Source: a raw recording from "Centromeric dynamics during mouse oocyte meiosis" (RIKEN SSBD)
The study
A collection of confocal time-lapses of mouse oocytes in meiosis, on SUMO, PIAS ligases, Sgo2 and PP2A at centromeres, and on centromeric cohesion. Sgo2 is a shugoshin, a family of proteins known to protect cohesion at centromeres.

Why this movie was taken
It is one of several recordings of oocytes expressing Sgo2-SunTag, apparently to follow Sgo2 in living cells. No other treatment or genotype is stated. Left panel: fluorescence, with Sgo2-SunTag in green and H2B-mCherry (chromosomes) in magenta, a maximum projection of 10 planes 2.5 µm apart, so signals at different depths overlap. Right panel: transmitted light, middle plane only. Field 30 µm, 0.085 µm per pixel. 141 frames, about 2.1 min apart, from 0 to 293.9 min; time zero is the first frame, whose meiotic stage is not recorded. Jumps of the whole field are probably the microscope re-centring. Images are smoothed, gamma 0.8, with one fixed contrast per channel for this movie alone, so a weak channel can show mostly background. Bleaching is uncorrected. The recording was not chosen for its content and may be uneventful.
Question the movie was meant to answer (inferred): where is Sgo2-SunTag relative to the chromosomes, and do its signal and the chromosome arrangement change over time?

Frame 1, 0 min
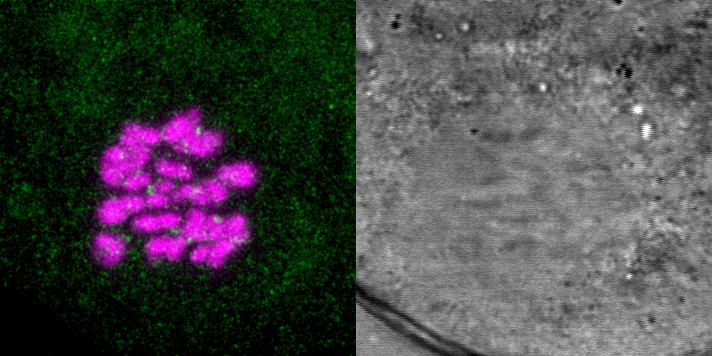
This is a mouse oocyte in meiosis. In meiosis I, each pair of homologues is held together as a bivalent by crossovers and by cohesin along the arms. The spindle pulls the two homologous centromeres toward opposite poles, and separase then cuts the arm cohesin so that homologues part. Work elsewhere shows that Sgo2 recruits PP2A to the centromere, which keeps Rec8 cohesin dephosphorylated and uncut, so sister chromatids stay joined until meiosis II. The SunTag, normally a peptide array that gathers many fluorescent antibody fragments, should let this recording test where Sgo2 sits and whether it persists.

The oocyte has already condensed its chromosomes and has no visible nuclear envelope. H2B marks roughly 20 compact, partly overlapping bodies, spread over about 13 µm rather than packed into a tight plate. Many are elongated and roughly parallel, as if stretched along a common spindle axis, and they lie in a smooth zone that excludes granular organelles, probably the spindle, a few micrometres from the cell edge. This best fits bivalents in prometaphase I to early metaphase I, though the stage is not recorded. Sgo2-SunTag is faint: a few small spots sit on or beside chromosomes, some perhaps at centromeres, above a grainy cytoplasmic background that may include unbound reporter.

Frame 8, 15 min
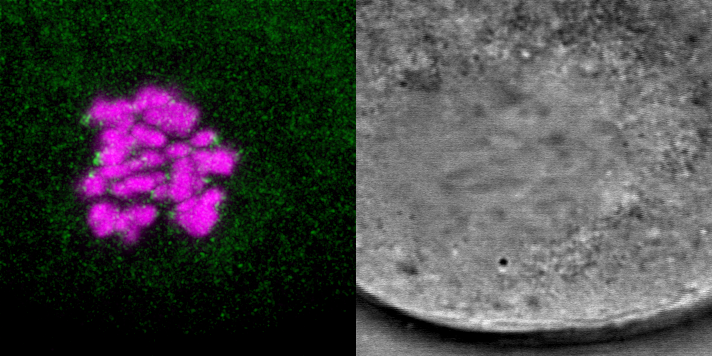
The spindle is still pushing and pulling the bivalents without gathering them into a plate. One chromosome that jutted out on the side away from the left-hand group at 2 min lies against its neighbours by 8 min, and from about 10 min a gap opens between two groups on the side nearest the cell edge. The set still spans about 13 µm, so these small rearrangements give no net congression. This fits prometaphase I, with kinetochores probably still gaining, losing or correcting microtubule attachments. Some apparent regrouping could come from the spindle tilting in the projection.

Sgo2-SunTag is somewhat clearer as small spots at chromosome tips, several on the two opposite outer flanks by 15 min. Mouse chromosomes carry their centromeres near one end, so this pattern would fit centromeric Sgo2 on homologues pulled toward opposite poles. Individual spots flicker between frames, however, so a real rise in Sgo2 is not established. No homologues visibly separate.

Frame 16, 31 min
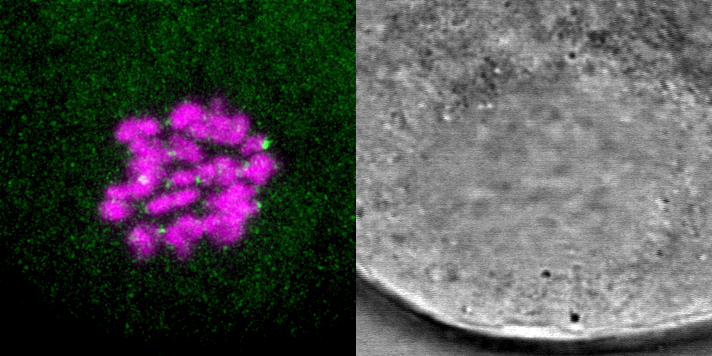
The spindle is still moving individual bivalents back and forth, as expected while kinetochores change or correct their microtubule attachments in prometaphase I. A small chromosome on the flank facing away from the left-hand group slides outward, stands clear of its neighbours at 21 min, then returns by about 2 µm to the group's edge by 23 min. This quick return argues against anaphase, in which partners would keep moving apart. The gap on the side nearest the cell edge has largely closed by 17 min, whereas a long central bivalent stays stretched throughout. The set forms no plate.

What appears to be the same small chromosome carries an Sgo2-SunTag spot at its outer tip at 23, 25 and 31 min, fainter at 29 min. This recurrence strengthens the case for Sgo2 at a centromere being pulled poleward. Other spots lie between chromosomes inside the group, so the earlier outer-flank pattern was too simple. Overall Sgo2 signal shows no clear trend.

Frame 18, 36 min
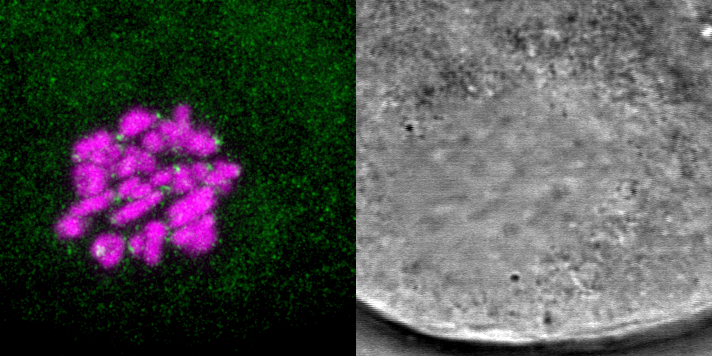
The spindle appears to be holding more bivalents under roughly parallel tension, though they are still spread out and form no plate. By 36 min the crowded mass on the side away from the left-hand group shows a long body parallel to the stretched central bivalent, which probably reflects pulling on its two homologues, though a tilt in the projection could also reveal it. No partners separate. The chromosomes shift several micrometres across the field, but nearby granules move largely with them, so most of this is not spindle migration.

Sgo2-SunTag again marks the outer tip of the small flank chromosome at 34 and 36 min, now pressed against its neighbours. A spot sits at one end of the central bivalent at 34 min and a short arc lies near its other end at 36 min, consistent with centromeres at both poleward tips, though never clearly together. A rounded chromosome nearest the cell edge carries Sgo2 signal within its outline in both frames; it is perhaps a bivalent seen end-on. No overall Sgo2 trend is evident.

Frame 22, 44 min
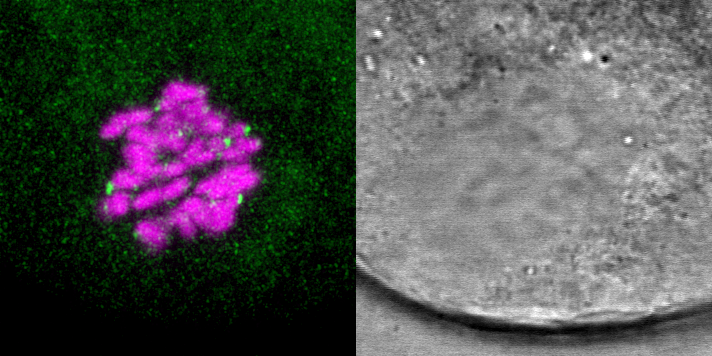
The spindle is lining up more bivalents along one axis, probably because more homologous kinetochores now pull against each other. On the left-hand flank, a compact chromosome lengthens outward by 40 min and keeps this stretched form to 44 min, roughly parallel to the central bivalent. The rounded chromosome nearest the cell edge moves closer to its neighbours, and a chromosome projecting on the side farthest from that edge no longer stands out at 44 min. The set is slightly narrower along the stretch axis, but rotation could contribute. It still forms no plate, and no homologues separate.

Sgo2-SunTag marks the outer tip of the newly stretched chromosome at 40 and 42 min. At 44 min, unusually distinct Sgo2 spots lie on both opposite flanks, which strengthens the case for centromeres facing the two poles. One right-flank spot was present at 42 min. Other spots come and go, perhaps slipping between the widely spaced planes, so an increase in Sgo2 remains unproven.

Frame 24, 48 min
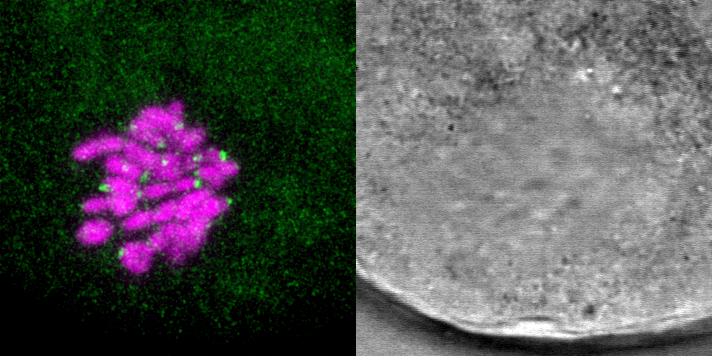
The spindle keeps the bivalents under roughly parallel tension but still does not gather them into a plate. By 48 min the central bivalents look slimmer and more clearly separated, and a curved chromosome on the left-hand flank extends outward again. A rounded chromosome lower on that flank stands clear of its neighbours. The set remains about 14 µm wide, so the slight narrowing in the last note did not continue. These movements probably reflect ongoing adjustment of kinetochore attachments, with some contribution from spindle rotation. No homologues visibly separate.

One slender central bivalent, about 5 µm long, has a distinct Sgo2-SunTag spot at one end and a fainter one at the other at 48 min. This is the best evidence so far for Sgo2 at both homologous centromeres, although a neighbour could supply either spot. The rounded chromosome nearest the cell edge keeps a spot on its outer side at 46 and 48 min. Single spots still flicker, but the brightest ones now average roughly a quarter to a third above the first 15 min, and there are more of them. This modest rise may mean that centromeres are gaining tagged Sgo2, or only that the parallel view exposes more chromosome tips.

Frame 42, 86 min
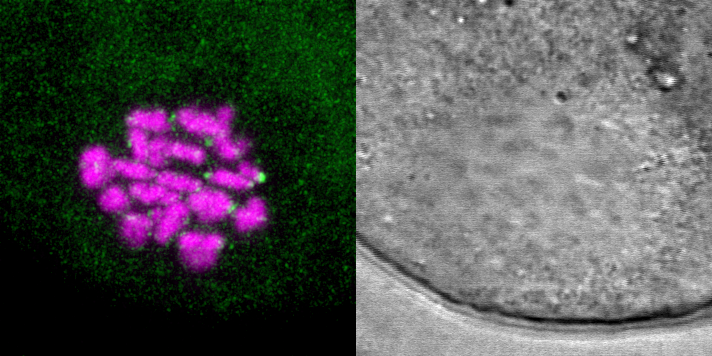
The spindle is spreading the bivalents apart, so they now stand out as individuals, but it still does not gather them into a plate. Long parallel bodies persist through the centre until 67 min, then by 73 min give way to shorter, rounder bodies with clear gaps between them. The common axis weakens at 73 to 80 min and partly returns by 86 min, tilted the other way, so turning of the spindle probably contributes to the change. Roughly 20 bodies remain, still in one group about 15 µm wide, which argues against homologues having separated. Some long bodies taken earlier for single stretched bivalents may have been two lying end to end, which weakens the two-ended Sgo2 evidence at 48 min.

Sgo2-SunTag recurs at the outer tip of one left-flank chromosome at 55, 67 and 73 min, and on the opposite flank from 55 to 67 min, supporting centromeres pulled poleward. Spots are only slightly fainter and sparser after 73 min, and one is bright at 86 min. The diffuse reporter near the spindle hardly changes, so the changed view is a likelier cause than bleaching or loss of Sgo2.

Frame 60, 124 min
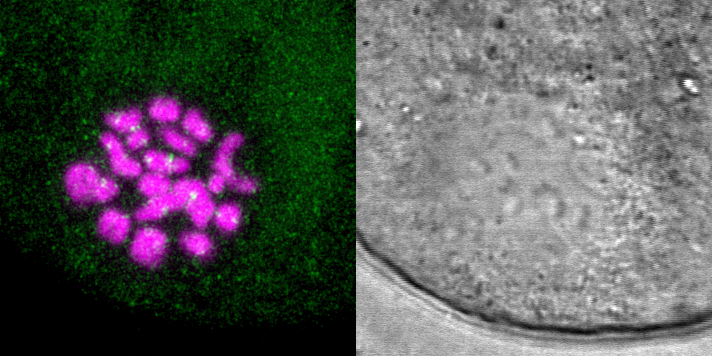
The spindle probably turns so that we increasingly look along its pole-to-pole axis, and the bivalents change from parallel bars to a ring-like scatter of rounder bodies. The lengthwise alignment is still clear at 92 to 99 min, breaks up from 105 min, and is largely gone by 118 to 124 min. The organelle-poor zone also becomes rounder, as expected for a spindle seen more end-on, though loss of common tension remains possible. About 20 bodies persist, so homologues have probably not separated. In such a view a metaphase plate would look like a spread disc, so the lack of a narrow band no longer rules one out.

Sgo2-SunTag supports the turn: spots sit at outer tips on both flanks at 92 min, including on a small chromosome that stands apart and rejoins by 99 min, but lie mostly within chromosome outlines by 118 to 124 min. Two bright spots share one chromosome at 118 min, perhaps its two homologous centromeres overlapping in projection. Spots are fainter at 124 min, but Sgo2 loss is not established.

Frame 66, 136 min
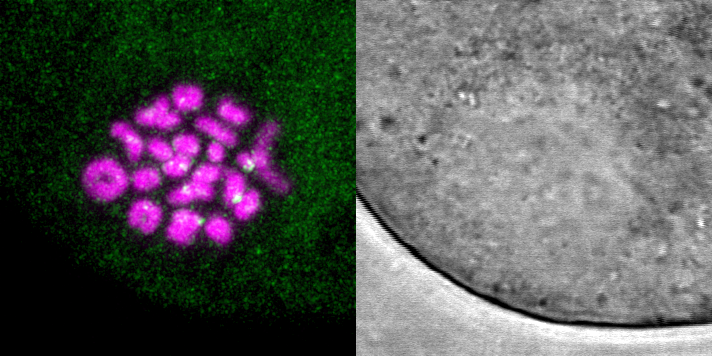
The spindle still appears to be seen roughly along its axis, and its bivalents spread into clearer, rounder bodies without dividing. Dark gaps open through the crowded centre from 128 to 130 min and largely persist, while the set widens only slightly, to about 17 µm. The roughly 20 to 23 visible bodies, with some overlap, are far fewer than the 40 expected after homologues part.

The large left-flank bivalent shows a dim centre at 126 min and forms a ring about 4 µm across by 132 and 136 min. It is probably held together by crossovers near both ends, its arms bowed apart between them; a neighbour shows a fainter hollow. The arched chromosome on the opposite flank dims, perhaps leaving the imaged depth.

Sgo2-SunTag is concentrated on a small body beside that arch at 134 and 136 min, and on a nearby chromosome from 132 min, consistent with centromeres. Spots elsewhere flicker, so no overall Sgo2 increase is established.

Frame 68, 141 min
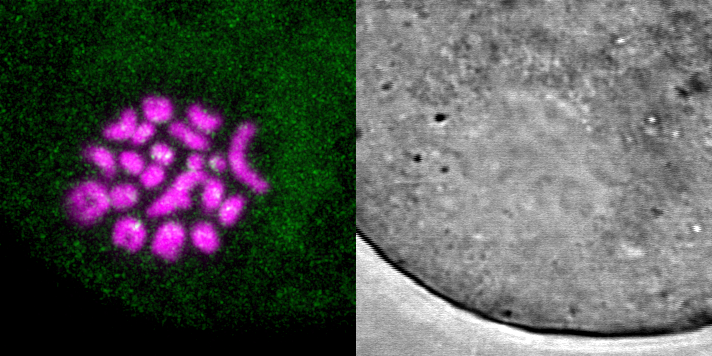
The spindle still appears to be seen roughly end-on, and it keeps the bivalents spread as a stable, undivided disc. I count 20 or 21 bodies at 141 min, depending on whether the central bar is one chromosome or two. That is close to the mouse's 20 bivalents and far from the 40 expected after all homologues separate, but the overlap means that one extra body cannot be excluded. The disc shifts along with the cell edge, so little of that movement is its own.

The arched chromosome on the flank opposite the ring bivalent brightens again into a smooth crescent, supporting the idea that it had only left the imaged depth. Two small chromosomes now lie side by side between the crescent and the central bar. A clear gap parts the crescent from the nearer of them, so the Sgo2-SunTag spots seen there at 136 min probably belonged to that body. Two central bodies merge into one bar, perhaps only by overlapping, and the ring's hollow blurs, probably because it tilts or changes depth.

Sgo2-SunTag on the small body fades but persists, while spots appear on a rounded chromosome and a small central one. This shifting suggests centromeres moving through depth rather than a net change in Sgo2.

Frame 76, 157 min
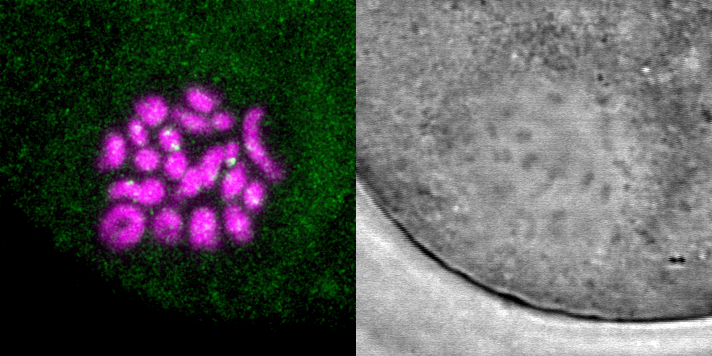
The spindle keeps the bivalents in an undivided disc, consistent with a metaphase I plate seen roughly along its axis. By 157 min about a dozen chromosomes show as dark bodies in the single transmitted-light plane, scattered through the organelle-poor zone. That so many share one plane supports a flat disc facing us. The disc turns slightly within its own plane and narrows to about 15 to 16 µm as the ring bivalent moves inward.

Individual bivalents still shift: the small body beside the crescent touches it at 147 to 149 min, then sits against its inner neighbour by 155 min. The ring's hollow is sharp at 149, 155 and 157 min but blurs at 151 min, supporting tilt or depth change rather than loss of its crossovers.

Sgo2-SunTag appears on the small body at 143 and 147 min, and repeatedly along the central bar, with two spots at 151 min, though an overlapping neighbour may contribute. Most spots lie within chromosome outlines, as expected if centromeres point along our line of sight. No sustained Sgo2 trend is visible.

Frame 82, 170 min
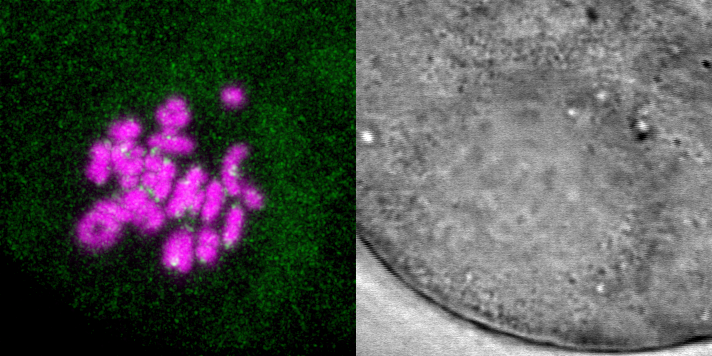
The spindle is probably turning back toward a side view, because the bivalents change from rounded bodies into roughly parallel bars without dividing. The change starts at 162 min on the flank with the crescent and is clear there by 164 to 166 min, while chromosomes elsewhere overlap more. The crescent shortens by 170 min, when a small body appears at its end.

The small body beside the crescent detaches from its inner neighbour from about 160 min. By 170 min about 3 µm of open space lies between it and the nearest chromosome. It may be a bivalent off the plate toward one pole, revealed by the turn, or a prematurely separated or never-joined homologue. This makes a fully aligned metaphase plate less likely than I suggested. The others form no two separating sets, so this is not anaphase.

Sgo2-SunTag supports the turn: spots move to bar ends, appearing at both ends of the central bar at 166 min and recurring at one end of the outermost bar from 166 to 170 min, as expected for poleward centromeres.

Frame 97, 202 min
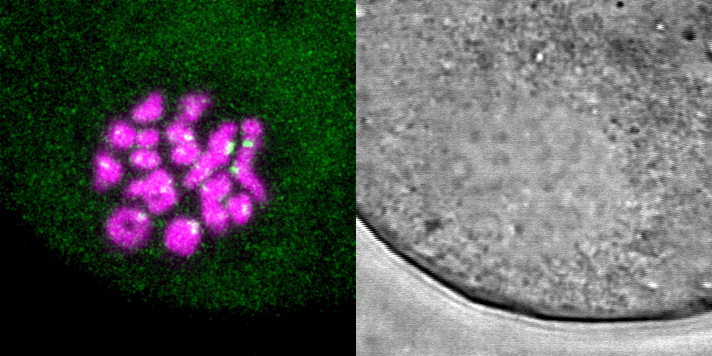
The spindle again seems to turn end-on, and its outlying small chromosome comes to overlap the main set, with no homologue separation. That body stays about 2 µm clear to 187 min, closes to about 1 µm by 193 to 195 min and overlaps an inner bar at 197 min. Bars shorten into round bodies over the same minutes, from 191 to 202 min. Because the two changes coincide, a body that remains off the plate and is now seen against it explains them as well as late congression does. At 197 min about a dozen bodies share the transmitted-light plane, one of them ring-shaped and inside the group, again supporting a disc facing us; the turn toward a side view was therefore partial and temporary.

The crescent is whole again by 172 to 176 min, so the small body at its end at 170 min was probably its own arm. At 200 to 202 min a different small chromosome stands out at the crescent's other end.

Sgo2-SunTag recurs near the crescent's bend from 176 to 202 min, perhaps because it is a cross-shaped bivalent with its centromeres along our line of sight and its distal arms splayed sideways. The bend is bright at 195 and 202 min but not between, so an Sgo2 increase there is unproven. A further spot lies between the crescent and the emerging small chromosome at 200 and 202 min.

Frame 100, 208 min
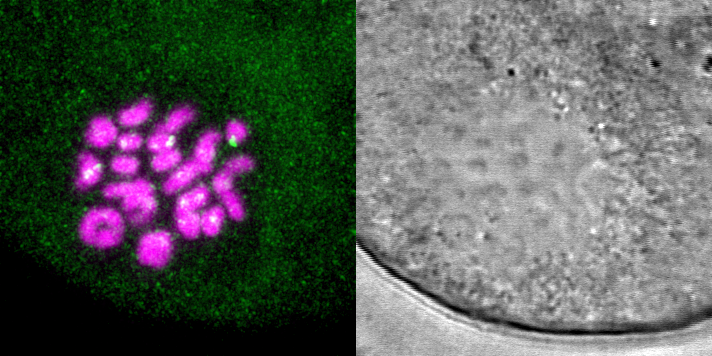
The spindle keeps most bivalents in an undivided, end-on disc about 15 µm across, while small chromosomes come and go at its rim. At 202 min one sits beyond the crescent's end; it dims at 204 min and is hardly visible at 206 min, when a similar small body appears beside the upper chromosomes, where the earlier outlier was last seen. By 208 min that body is gone and one stands alone near the 202 min position. Two chromosomes entering and leaving the imaged depth explain this best, because the first fades in place rather than travelling; a single chromosome jumping about 5 µm in 2 min is less likely. The earlier outlier may therefore still lie off the plate, hidden in this view. The crescent keeps both arms without either body.

Sgo2-SunTag lies on the group-facing side of the rim body at 202 and 208 min and of the upper body at 206 min, perhaps a centromere attached to spindle microtubules in each. The crescent's bend carries Sgo2 again at 206 min, and the central bar's spot persists to 206 min, then disappears. No overall Sgo2 trend emerges.

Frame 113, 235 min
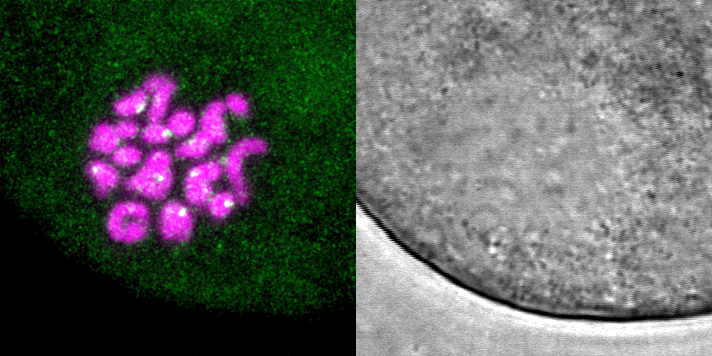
The spindle probably rocks back and forth while it keeps its bivalents undivided. At 223 and 231 min the chromosomes lengthen into parallel bars and the small rim chromosome stands 1.1 to 1.6 µm clear of them, displaced along the direction of the bars. At 227 and 235 min they become rounder and it returns to the neighbouring bar's end. This coupling suggests that it sits off the plate toward one pole, and that tilt produces much of its apparent travel. At 214 to 216 min a second small body appears beyond the upper chromosomes while this one remains beside the crescent, supporting two separate small chromosomes.

Sgo2-SunTag stays on the rim chromosome's group-facing side through 223 min, fades, then is bright on the same side at 229 and 233 min, probably marking one centromere that drifts in and out of the sampled planes. Sgo2 also lies at several bar ends at 223 min, as expected for poleward centromeres, and recurs on a chromosome beside the crescent from 227 to 235 min. The ring and crescent persist; neither anaphase nor a sustained Sgo2 change is visible.

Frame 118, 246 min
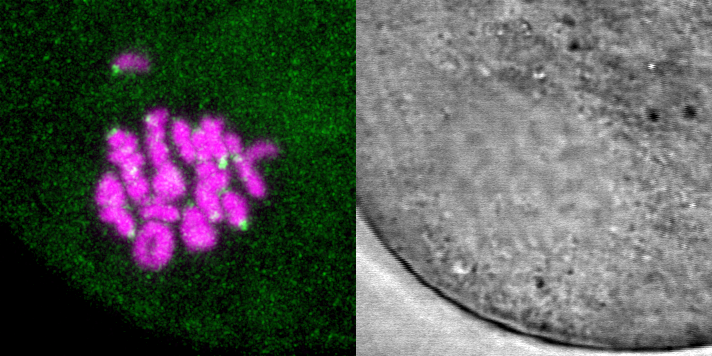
The spindle probably tilts back toward a side view, and this exposes one chromosome lying well off the main set, toward one pole. The bivalents are still rounded at 237 min, become roughly parallel bars by 239 min and stay that way to 246 min, without separating. A small body appears dimly beyond the upper chromosomes at 237 min, as if entering the imaged depth. It then stands about 4 µm clear along the bars' direction. The rim chromosome near the crescent is visible separately at 237 min, so there are indeed two such bodies. Whether the isolated one is a bivalent or a single homologue remains open. The ring bivalent stays open and round throughout, so the set did not simply turn rigidly through a large angle.

Sgo2-SunTag marks the isolated body's group-facing side at 241 min and one tip at 244 and 246 min, probably a centromere. Spots also persist at the lower ends of bars on both flanks from 241 min, fitting poleward centromeres. Their greater visibility beyond the chromatin need not mean more Sgo2.

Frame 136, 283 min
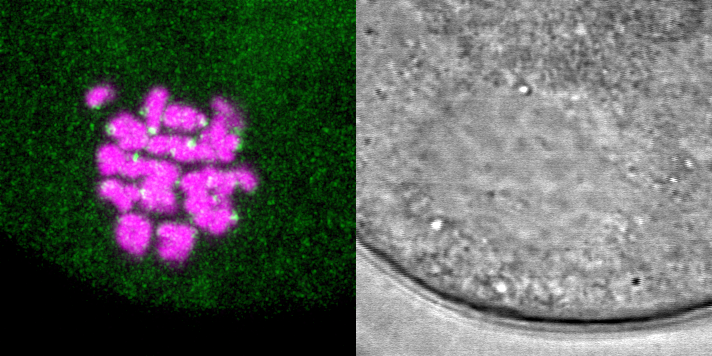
The spindle probably tips from one direction to another, so its bivalents switch their common alignment without dividing. Parallel bars point roughly toward the nearby cell edge until 271 min, but by 277 min they lie nearly parallel to that edge, and they remain so at 283 min. The ring bivalent and its neighbour still occupy the same side of the group, so the whole disc did not rotate in its own plane. A near end-on spindle could produce this change by tilting modestly, although some rearrangement inside it is possible.

The isolated chromosome closes most of its gap, from about 3.5 µm at 252 min to 0.7 µm at 265 min, while the bars stay long. Tilt explains this poorly, so it may be moving toward the plate, but it is still about 1 µm clear at 283 min. Once the axis has switched, a second small chromosome stands out on the opposite flank from 277 to 281 min.

Sgo2-SunTag repeatedly marks the same tip of the isolated chromosome and never clearly the other. The second small chromosome carries a spot at its far, outward tip at 277 and 281 min. One marked tip on each, facing opposite ways, would fit two unpaired homologues, each with one terminal pair of sister centromeres, though bivalents with a hidden second spot are possible. Spots also sit at the ends of bars on both flanks at 277 and 283 min, as expected if centromeres reorient with the spindle axis. They are brighter and more numerous then, but the new view may expose more tips.

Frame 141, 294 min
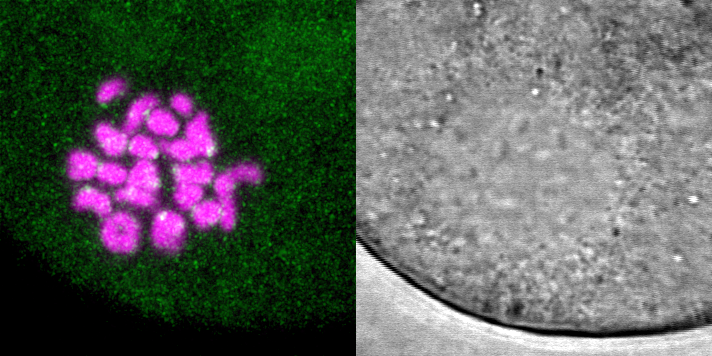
The spindle probably tips back toward an end-on view, and its bivalents shorten from parallel bars into rounder bodies without dividing. The change builds from about 290 min: the crescent's two arms open out beside its neighbours, and the ring bivalent's hollow sharpens from 288 to 294 min. The long bar across the centre at 292 min resolves at 294 min into two bodies with a narrow neck, so it was probably two chromosomes end to end. With still only about 20 bodies, most homologues have probably not parted. The isolated chromosome remains about 1 µm apart, so the approach I noted has stalled. One or two unaligned chromosomes need not explain the lack of anaphase, because in other work a few misaligned or unpaired chromosomes give only a weak checkpoint response in mouse meiosis I [PMC3898714].

Sgo2-SunTag again follows the view. Spots sit at bar ends at 286 to 288 min, one recurs on the chromosome at the flank opposite the ring until 292 min, and by 294 min most are faint and within chromosome outlines. After nearly five hours Sgo2 still marks probable centromeres. The diffuse reporter around the spindle is now nearly twice as bright as at the start, so tagged protein has probably kept accumulating, while the spots show no matching steady rise.

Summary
In meiosis I, the spindle pulls homologous centromeres toward opposite poles, while crossovers and arm cohesin hold each bivalent together until separase cuts that cohesin. In other work, Sgo2 brings PP2A to centromeres and protects the cohesin there [PMC5612927].

This oocyte, probably in prometaphase I or metaphase I, showed no anaphase in 294 min. At 0 to 48 min many chromosomes lay roughly parallel, as if under tension along one axis, in an organelle-poor zone near the cell edge. By 118 to 157 min they were a ring-like scatter of rounder bodies, 20 or 21 at 141 min, close to the expected 20 bivalents. Parallel bars returned partly at 162 to 170 min, at 223 and 231 min and at 239 to 288 min, with rounder forms between and at 294 min. Spindle tilt probably explains most of this, although microtubules were not labelled. Small chromosomes stood off the main set at 88 to 94 min and repeatedly from about 160 min, mostly when the others looked like bars, and one was still about 1 µm apart at the end.

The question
The movie answers this partly. Sgo2-SunTag forms small spots on chromosomes, often at tips facing outward along the bars (44, 92, 166, 223 and 277 to 283 min), as expected for poleward centromeres. When chromosomes look round, most spots lie within their outlines (118 to 157 and 294 min). The small rim chromosome has a clear spot from 208 to 233 min, and the isolated one has a spot at one tip from 241 min. No centromere marker was imaged, so centromeric identity is inferred.

The diffuse reporter near the spindle nearly doubles over the recording, so tagged protein probably keeps accumulating and bleaching does not dominate. The brightest spots gain roughly a quarter to a third over the first 50 min, then vary with the view without a steady trend. The 2.5 µm plane spacing and the changing view leave the true change at centromeres uncertain. In another oocyte of the same set, homologues separated at about 134 to 139 min and most Sgo2 spots disappeared within about 10 min. The persistent spots here therefore fit an oocyte that has not entered anaphase.

The chromosome arrangement changes repeatedly, without segregation.

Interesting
1. Two small chromosomes of similar size stay apart at times (two seen at 141, 216, 237 and 277 to 281 min). The isolated one shows Sgo2 at one tip only from 241 to 294 min, and at 277 and 281 min the other carries it at its opposite-facing tip. They could be the unpaired homologues of one small chromosome, or small bivalents that fail to align; I am confident of the isolation, not the cause, and the count of 20 or 21 does not decide. Finer z-sections with kinetochore and microtubule labels would count the centromeres and show their attachments.

2. One bivalent shows a ring with a central hollow from 132 to 294 min, probably because crossovers near both ends hold its arms apart. Confidence is moderate to high. Chromosome spreads with centromere and telomere labels would test this, and Mlh1 staining in earlier oocytes would show how often two distant crossovers form.

3. The chromosomes alternate between bars and round bodies while remaining near the cell edge. The spindle may rock because its cortical or actin anchoring is loose, but real changes in tension are possible; confidence is moderate. Labelling spindle poles in 3D, with and without actin disruption, would separate these.

